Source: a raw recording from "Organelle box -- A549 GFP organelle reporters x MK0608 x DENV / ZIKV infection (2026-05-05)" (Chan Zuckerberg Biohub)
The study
Live A549 human lung adenocarcinoma cells carry one GFP organelle marker and one mCherry virus reporter. Wells combine MK0608, an inhibitor of viral genome replication, or DMSO with no infection or infection by dengue (DENV) or Zika virus (ZIKV).

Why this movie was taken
It is one of 16 fields from well D2, uninfected with DMSO vehicle, a control condition; nobody chose it for what it shows. Four panels of one field: top left, GFP-G3BP1 (stress granule marker), maximum projection that may not span the cells' whole depth; top right, label-free phase, one plane; bottom left, mCherry pAL40 (DENV infection sensor); bottom right, merge, GFP green and mCherry magenta. From general knowledge, not the record, such sensors are anchored in the endoplasmic reticulum and move into the nucleus once cut by viral protease. Spinning-disk confocal, 0.353 µm per pixel. Four frames, at 0, 6, 12 and 18 h after the first; no virus was added here. Cells can move, divide or detach unseen between frames. Fluorescence has fixed contrast, gamma 0.7, and may saturate; bleaching, drift and focus are uncorrected. Fields of one well may overlap.

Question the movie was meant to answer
Without virus or antiviral, how are G3BP1 and the sensor distributed in the cells, and do their distribution, brightness or the cells themselves change over 18 h?

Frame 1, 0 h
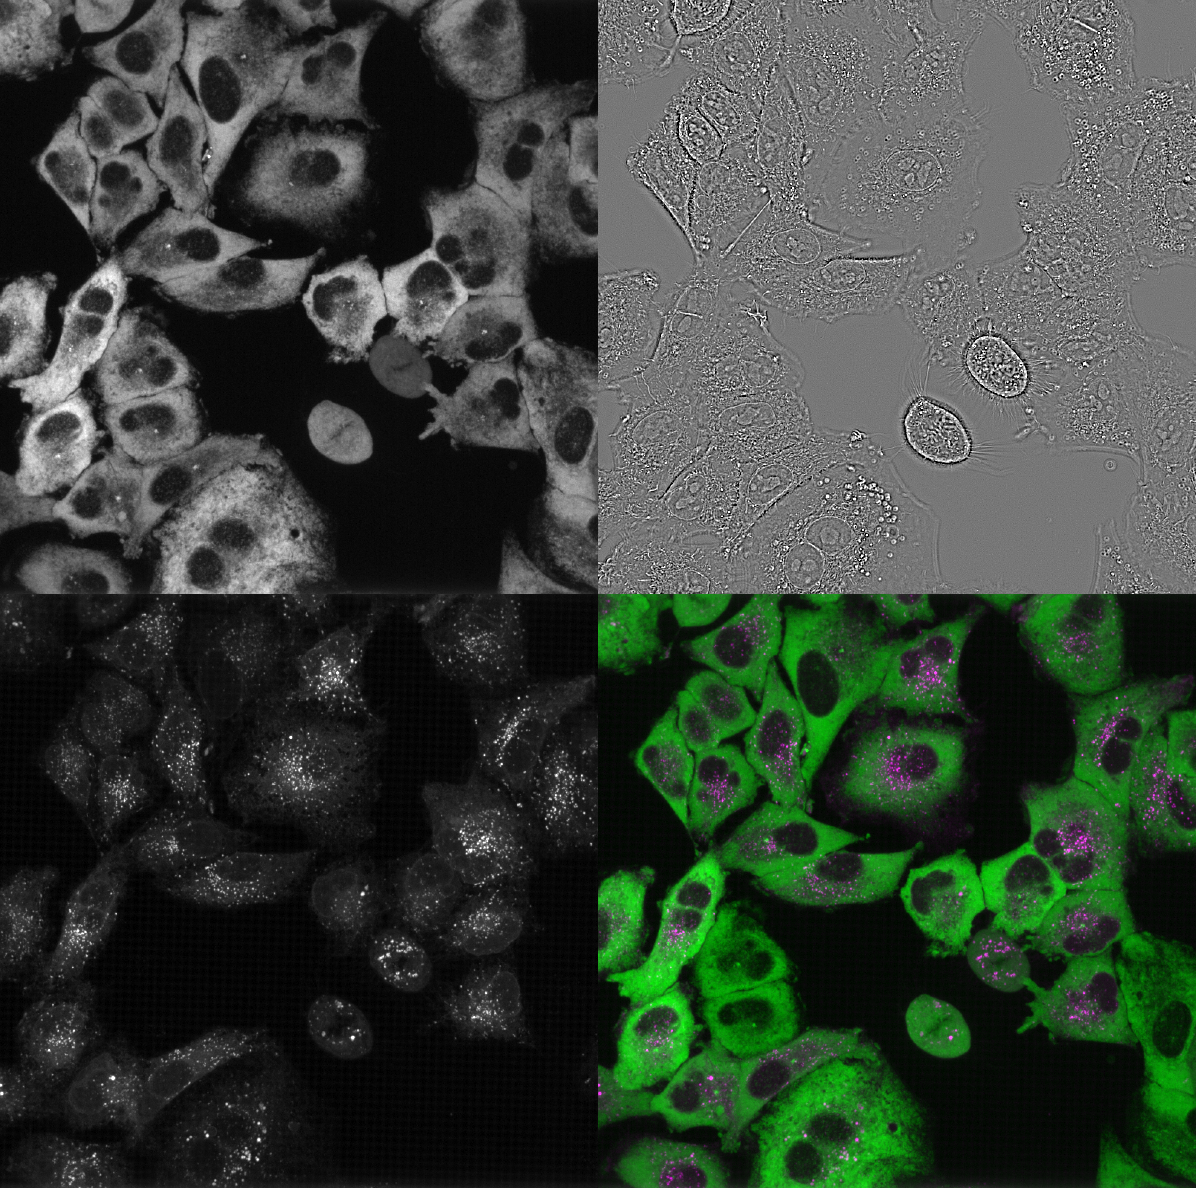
These A549 cells are unstressed and proliferating, and they set the baseline for virus-infected wells. G3BP1 is an RNA-binding protein that normally stays dispersed in the cytoplasm; when translation stalls, it condenses with untranslated mRNA into stress granules [PMC10830107]. Here it fills the cytoplasm smoothly and is kept out of the nuclei. A few cells hold one or two small bright dots beside the nucleus, far fewer than a stress response would give, and their identity is unclear. Expression differs from cell to cell.

The sensor does not accumulate in nuclei, as expected without viral protease, but nuclei are not empty of signal either: in a typical cell the haze over the nucleus is about as strong as in the adjacent cytoplasm, perhaps from overlying cytoplasm or a little free sensor. Fine rims outline several nuclei, fitting ER and nuclear envelope. Many brighter puncta cluster near the nucleus, probably lysosomes or autophagic bodies, where mCherry is known to keep fluorescing [PMC3931630], though sensor aggregates are possible. A few G3BP1-expressing cells, including two neighbours bordering the central gap, carry no sensor above background, so reporter expression is mosaic.

Two cells in the gap are in mitosis, apparently metaphase. They have rounded up, held by retraction fibres in phase, and with the nuclear envelope gone G3BP1 spreads throughout, excluded only from a dark bar of aligned chromosomes. A third rounded cell, cut by the edge of the field, is probably mitotic too. Most neighbours are spread in interphase; several have lobed or paired nuclei, including a very large binucleate cell with refractile vesicles. Open gaps, over a quarter of the field, leave room for growth over 18 h.

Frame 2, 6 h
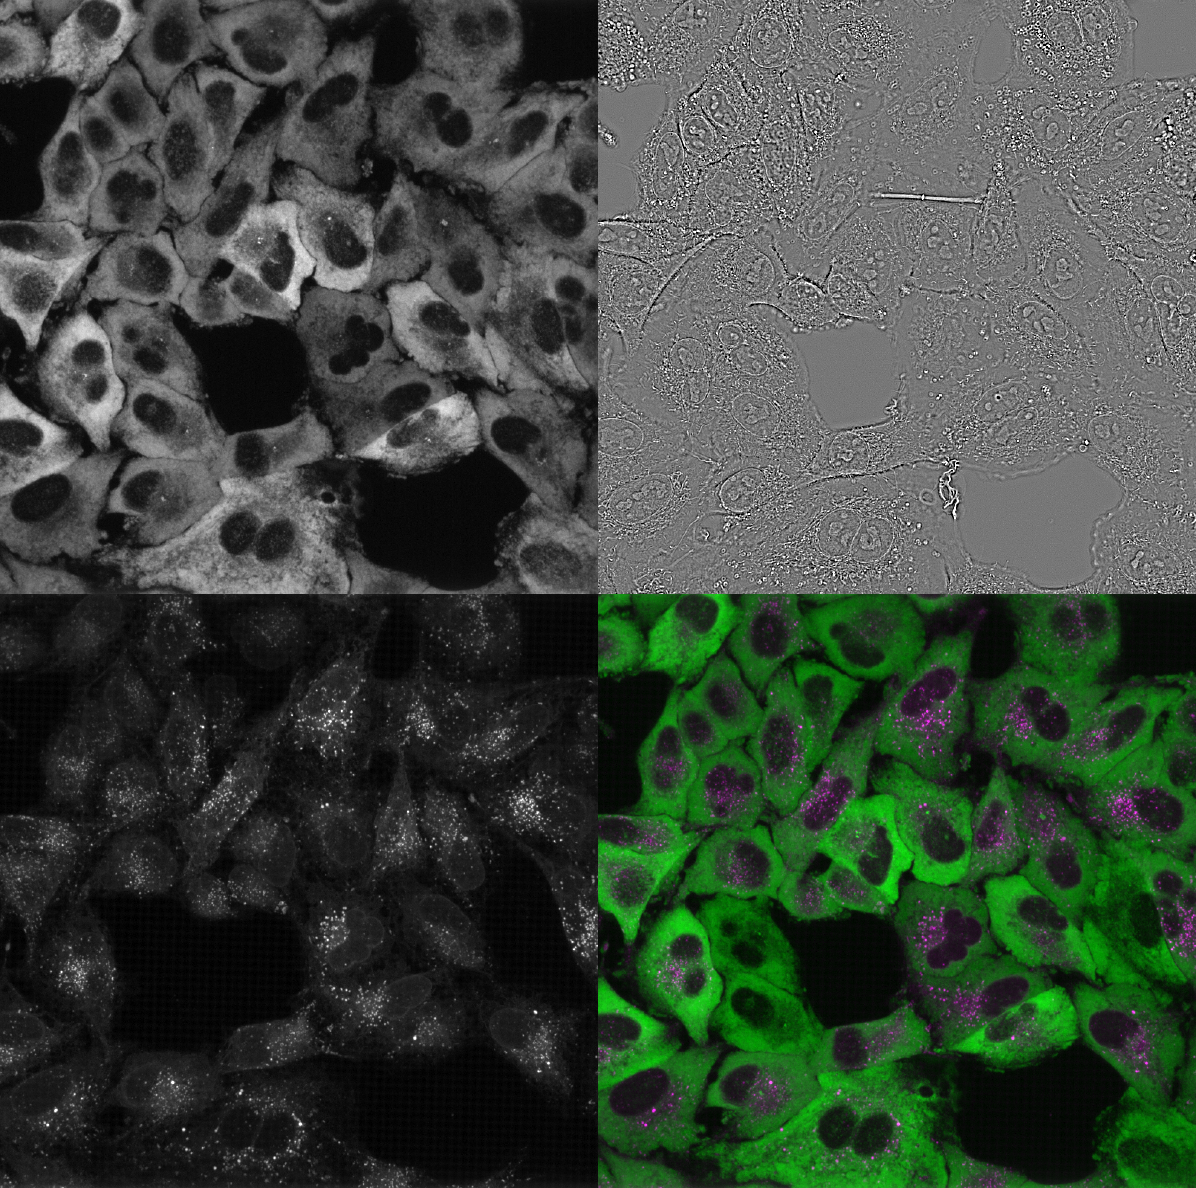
The cells are still growing and moving, and the layer is closing up. The field holds more cells than before. About half of the large central gap is now occupied, leaving two smaller holes, and cell-free area across the field has fallen by more than half since 0 h. Division, migration and entry from outside the field probably all contribute, but six-hour steps cannot separate them. None of the rounded mitotic cells remains. They most likely divided and their daughters flattened, although nobody could trace them here. Two small, closely apposed cells beside the central hole look like daughters of a recent division, with G3BP1 less sharply excluded from their nuclei, perhaps because they are not yet flat and cytoplasm overlies them.

The giant binucleate cell persists, its two nuclei still side by side. G3BP1 in the cytoplasm around them is about a fifth weaker than at 0 h, although the cell has not divided, so spreading or bleaching is likelier than dilution among daughters.

G3BP1 remains diffuse and cytoplasmic with only occasional dots, so crowding has not triggered stress granules. Sensor puncta still cluster beside the nuclei, though bright ones are somewhat sparser than at 0 h. The faint haze over nuclei is unchanged, so there is no sign of nuclear entry. Faint sensor rims around several nuclei fit some protein residing in the nuclear envelope and ER, as designed.

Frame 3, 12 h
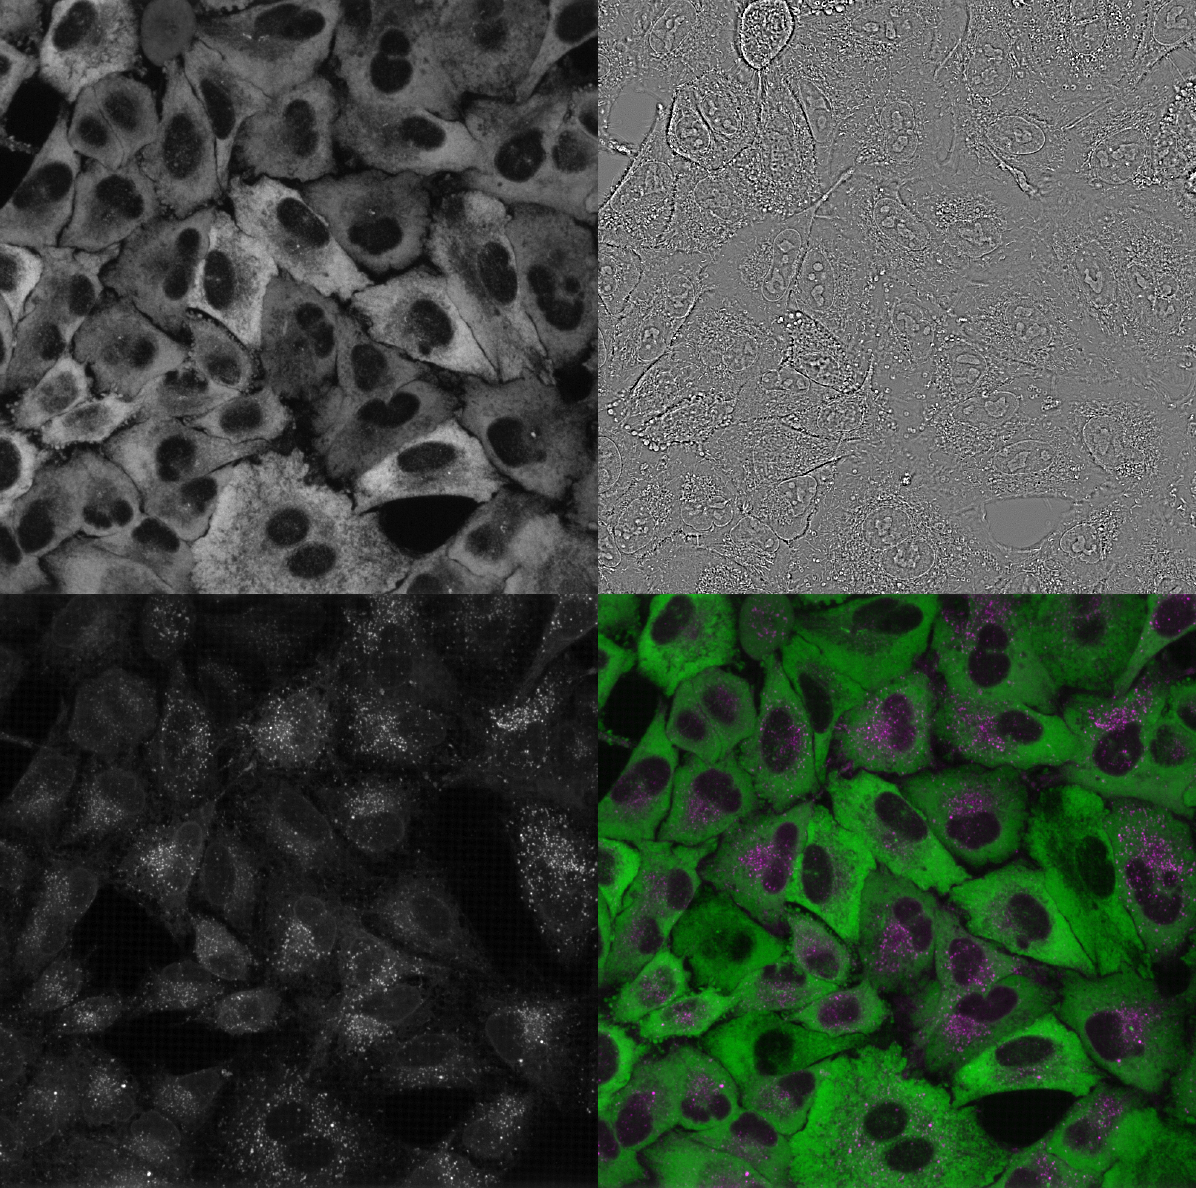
The cells have nearly completed the layer: the central gap has closed, the lower one has shrunk to a lens-shaped space of roughly 440 µm², about a quarter of its area at 6 h, and only small openings remain at the field's edges. Spreading and migration into free space, plus division, are the likely causes. Two small, adjacent cells near the sensor-free patch, with matching G3BP1 levels and beaded, fringed edges, look like recent daughters still flattening. At the edge of the field, one cell has rounded up on retraction fibres and G3BP1 fills it without a clear nuclear shadow. It is probably in early mitosis: no chromosome plate shows, and its sensor puncta are scattered without the central clear zone seen in the metaphase cells at 0 h. Detachment is less likely but not excluded.

The giant binucleate cell has re-spread with a broad ruffled margin and its nuclei have turned relative to each other, so it is motile but still undivided.

G3BP1 stays diffuse, with only rare dots despite near-confluence, and has become dimmer within cells, including the undivided giant. Sensor puncta remain perinuclear but bright ones are sparser again, while the haze over cytoplasm and nuclei holds steady. Several cells contain G3BP1 but almost no sensor, as at 0 and 6 h, so such cells could not report infection reliably.

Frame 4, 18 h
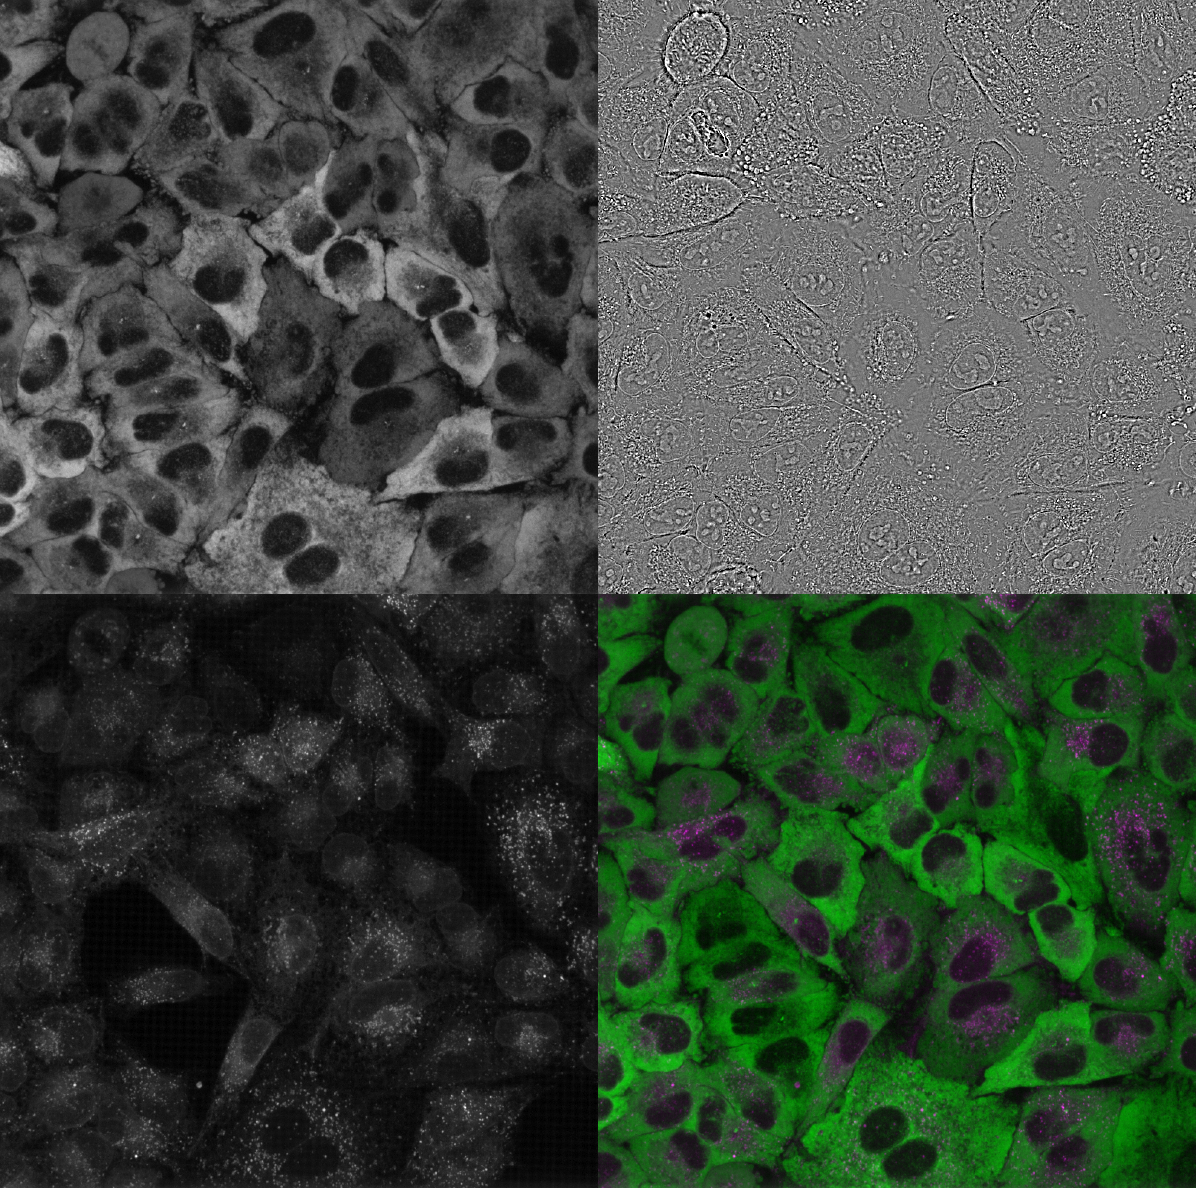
The cells keep dividing as they complete the monolayer, and neighbours have closed the last lens-shaped space. Two strongly G3BP1-expressing cells near the centre appear to have been replaced by two pairs of smaller, equally bright cells, probably daughters. The patch lacking sensor now holds about four such cells instead of two, with a sensor-positive cell among them, suggesting that these also divided and that their lack of expression is inherited.

Near the edge of the field, a round cell shows G3BP1 throughout, a faint central bar that fits a metaphase plate, and sensor puncta pushed aside to leave that zone clear. It is probably not the round cell of 12 h: its G3BP1 is nearly twice as bright while the field as a whole has not brightened, and mitosis lasting over six hours would be unusually prolonged. Below it, a smooth-edged, tapered cell is almost filled with G3BP1 around a faint nuclear shadow, perhaps rounding up or just re-spreading. The giant binucleate cell remains undivided.

G3BP1 stays diffuse with sparse dots, so neither confluence nor 18 h of imaging has triggered a stress granule response. Bright sensor puncta are again sparser, now about half as dense across the cells as at 0 h. The haze between them has not faded, so bleaching alone is a poor explanation; turnover, dispersal, dilution by division or a focus shift remain possible. The haze over nuclei is still roughly as strong as in the cytoplasm and has not brightened, so there is no sign of sensor accumulation.

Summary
These unstressed, uninfected A549 cells spend the movie growing into a closed layer. G3BP1, an RNA-binding protein known to condense into stress granules when translation stalls, stays dispersed in the cytoplasm and outside interphase nuclei. At 0 h the cells leave wide gaps, and two are rounded in apparent metaphase, with G3BP1 spread throughout except over the chromosomes; a third round cell at the field's edge is probably mitotic too. By 6 h all are gone, probably having divided, and cells occupy about half of the central gap. By 12 h one lens-shaped space of roughly 440 µm² remains among the central cells, and by 18 h it has closed. Division, spreading and migration probably all contribute. Small paired cells at 6, 12 and 18 h suggest recent divisions, and a cell with a probable metaphase plate at 18 h shows that proliferation continues. A giant binucleate cell persists, reshaping its margin without dividing. The sensor remains in a haze, perinuclear puncta and faint nuclear rims.

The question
The movie answers this largely. All four frames show diffuse cytoplasmic G3BP1 with rare dots, and sensor puncta beside nuclei that gain no signal. Localization is therefore stable, with no stress granule response and no sign of sensor cleavage at these time points. Nuclei are not blank, however: the sensor haze over them roughly matches the neighbouring cytoplasm throughout, as it does in other uninfected fields, so an infection readout must rise above that baseline. The cells do change, with open area falling from over a quarter of the field to almost none. Brightness changes too. G3BP1 in cell-covered area falls about a fifth by 12 h and then levels off; it falls about a third in the giant cell, which never divides, so dilution by division cannot be the only cause, and thinner spreading or bleaching could contribute. One uninfected field with MK0608 showed no such net fall. Bright sensor puncta become sparser at each step and about half as dense by 18 h, while the haze holds steady. Puncta also thinned in the other uninfected fields checked, so the loss needs no virus, but turnover, dispersal, division and focus are not separated. Six-hour steps could miss transient granules, and one field cannot represent the well.

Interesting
1. Sensor puncta form without virus, and at 0 h they lie on both sides of the mitotic chromosomes, so daughters probably inherit them. They may be lysosomes, where mCherry is known to stay fluorescent [PMC3931630], or aggregates. I am confident of the puncta and their thinning, unsure of their identity. LysoTracker or LAMP1 labelling, bafilomycin and immunostaining for other parts of the sensor would test this.

2. A patch of cells carries G3BP1 but no sensor above background, from two cells at 0 h to about four at 18 h, and a few others elsewhere in the field also lack it. This suggests inherited silencing or loss of the reporter, which would hide infection in those lineages. Confidence is moderate, because lineage was not tracked. Faster imaging, sorting and copy-number or expression measurements would help.

3. The giant binucleate cell stays motile but undivided for 18 h, and other cells have strongly lobed nuclei. Failed cytokinesis followed by arrest is possible, as are fusion or a long cycle. Persistence is fairly certain, the cause unknown. Longer tracking with a FUCCI cell-cycle reporter, DNA content and p21 staining would distinguish them.

